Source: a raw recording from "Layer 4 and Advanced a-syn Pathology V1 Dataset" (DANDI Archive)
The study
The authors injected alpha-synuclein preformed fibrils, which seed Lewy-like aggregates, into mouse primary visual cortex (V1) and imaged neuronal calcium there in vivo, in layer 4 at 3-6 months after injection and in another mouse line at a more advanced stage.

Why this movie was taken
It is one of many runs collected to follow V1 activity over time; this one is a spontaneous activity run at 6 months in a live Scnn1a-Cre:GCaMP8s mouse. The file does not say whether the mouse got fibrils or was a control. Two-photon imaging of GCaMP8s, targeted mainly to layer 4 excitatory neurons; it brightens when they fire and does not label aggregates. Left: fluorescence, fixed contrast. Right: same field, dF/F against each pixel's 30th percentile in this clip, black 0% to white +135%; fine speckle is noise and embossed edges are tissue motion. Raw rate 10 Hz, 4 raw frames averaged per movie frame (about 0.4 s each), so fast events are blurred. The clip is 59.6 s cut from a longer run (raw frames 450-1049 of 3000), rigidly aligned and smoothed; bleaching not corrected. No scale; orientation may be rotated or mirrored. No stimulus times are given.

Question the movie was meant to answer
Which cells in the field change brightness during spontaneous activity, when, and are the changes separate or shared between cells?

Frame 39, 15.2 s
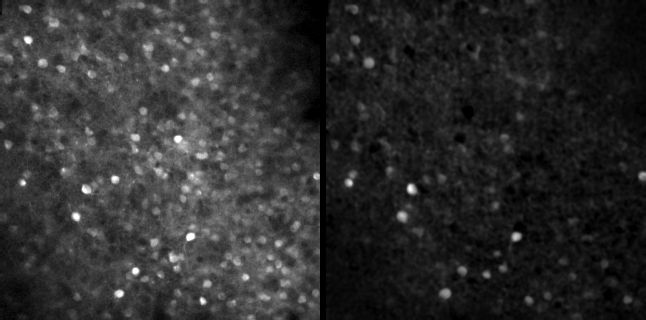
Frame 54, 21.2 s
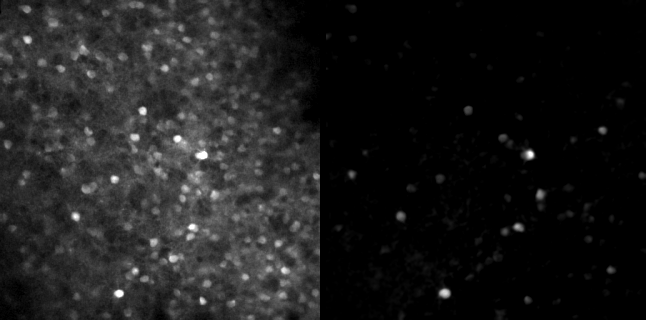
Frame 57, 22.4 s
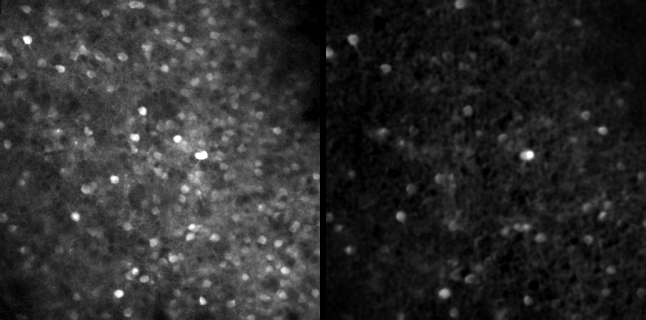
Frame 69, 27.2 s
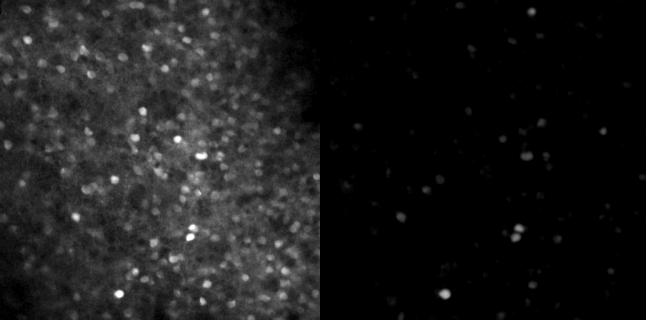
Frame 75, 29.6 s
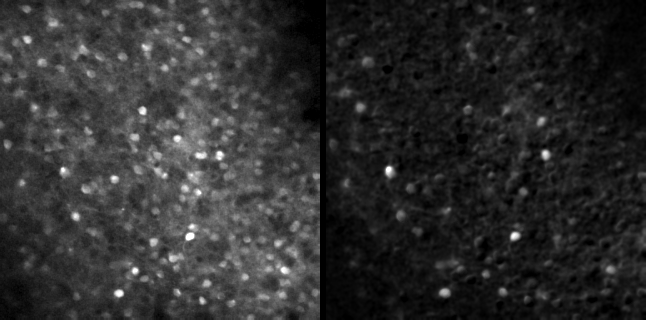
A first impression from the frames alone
Two touching neurons trade dominance repeatedly, not just once. Seen: the lower cell leads at 13.6-18.4 s, the upper at 20.4-23.6 s, both are active at 25.2-27.2 s, the lower leads at 28.8-32.0 s, both are raised at 34.0 s, the lower leads at 35.6-36.0 s, the upper at 40.8-50.8 s, the lower at 52.4-54.4 s, the upper at 56.0 s and the lower again from 57.6 s. At 15.2 s the upper position looks dark while the lower is bright. Inference: adjacent cells could compete through a shared inhibitory interneuron, or simply receive different inputs. The phases of joint activity argue against strict exclusion. Fluorescence spill between touching cells would make them look more alike, so it does not easily create alternation, but small tissue shifts could move light from one mask to the other.

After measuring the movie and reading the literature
Neighbouring neurons take turns; competition is unproven
In one pair of touching neurons in mouse visual cortex, the brighter cell changes several times in a minute, but swaps are no more frequent than when one trace is slid in time, and one minute of one pair is too little to tell competition from independent activity.

Limits first. The claim of competition needs a negative relation over a long run, 10 Hz demixing, and stimulation of one cell. Only the first could be tried, on one pair for 59.6 s of a 300 s run, and the test has low power. The cause of the alternation is therefore untested.

What is seen. In 1 of 1 pair the brighter cell changes repeatedly. The lower cell is on from about 11 to 18 s, the upper from 19, both near 25-27 s, then the lower leads, the upper leads at about 39-50 s, and the lower again from 52 s, with a brief near-tie at 56 s. Processes brighten with their own soma. Residual shift does not follow the difference. Averaging four raw frames blurs fast events but could not create bouts lasting many seconds; clipping flattens peaks, and rigid alignment leaves depth motion unmeasured. The excerpt sets which bouts are included and thus the sign of a correlation. The upper cell is not suppressed at 15.2 s as far as can be seen: it was at baseline from the start.

Does one cell suppress the other? Over the full clip 0 of 5 readouts reached significance for opposition: +0.18, +0.18, +0.02, -0.04, -0.23. Swaps were not more frequent than in shifted traces in any of 4 counts.

Against this reading: from frame 30 all readouts are negative, and 2 of 4 reach nominal p below 0.05 (-0.29 and -0.38), with fewer joint frames than expected. That start was chosen after the event, and 845 of 6441 pairs in the field are more negative in the same window. The upper trace also resembles the lower one 8-12 s earlier (r about 0.56), which is post hoc but does not fit simple independence. Simulated full suppression was found in 18, 7 and 10 of 21 trials by readout, and half suppression hardly above false alarms. Failure to find competition is therefore weak evidence of absence.

Near neighbours were not consistently more opposed than far pairs: the negative fraction was higher near than far in 2 of 6 movies (5 of 22 near pairs in this one), on small counts. The pair itself was not found in the 2 other movies of this mouse.

The simplest account, by inference, is two neurons with slow bouts and different inputs. PMC8376248 is the nearest paper opened, with ensembles of differing activity in layer 2/3; what is left as new is this one pair. Fibril status is unknown. No source paper was found.

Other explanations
1) Competition through a shared inhibitory cell, about 8%. For: the post hoc window and joint-frame deficit in 2 of 4 readouts. Against: no full-clip opposition, no excess of swaps, and short-term changes not opposed (0.4 s +0.15, 1.2 s +0.01, 2 s -0.02, 3.2 s -0.04; shared noise may raise the shortest). Not excluded, since power is low. Stimulation of one cell is not possible here.
2) Opposite loading on field-wide slow modes or a slow sequence, about 15%. Removing 1, 2, 3, 5 components leaves r -0.20, -0.34 (p 0.08), -0.18, +0.10, unstable. The 8-12 s lag would fit a sequence. Locomotion or pupil would be needed.
3) Motion moving light between masks, about 1%: difference-shift r 0.05, 0.08; depth motion cannot be measured.
4) Spill or saturation, about 1% as sole cause: cannot make opposite changes, but clips peaks and biases r upward.
5) Fibril effect: treatment of the mouse unknown, not testable.

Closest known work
Nearest, passages opened: PMC8376248, spontaneous ensembles in mouse visual cortex layer 2/3 by two-photon imaging; shows cells with opposite locomotion correlation and tests coactivity by circular shifts. Same: spontaneous activity and type of null. Differs: layer 2/3, and no touching-pair alternation in the passages read. PMC8643497, passages opened: fibril-seeded mice, layer 2/3 somatosensory cortex; pairwise correlation unchanged when stationary, higher during whisking; differs in area, layer and question. PMC4091703, passages opened: slices, functional links biased to short distances with some distal. PMC11015011, not opened, abstract only: visual cortex ensembles with activated and inactivated cells during stimulation; differs in being stimulus-driven. Left as new: only the description of this one pair.

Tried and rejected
My first draft said alternation is by chance and that strong exclusion is excluded; the power test does not support that strength, so it is withdrawn. Its positive control suppressed an already coupled or uncoupled real trace once and overstated power. Far partners (10 of 10 top-five partners at least 29 px from the other cell) is dropped as evidence, because most cells in the field are far. Rejected as evidence: clipped masks alone; window from frame 30, chosen afterwards; component removal, unstable. Circular shifts join unlike ends, which can add a false swap and makes p values approximate; with slow traces they gave 2-3 of 21 false detections at p<0.05. Cell lists were automatic. Not run: demixing at 10 Hz and the remaining 240 s of the run, as raw data are not available.

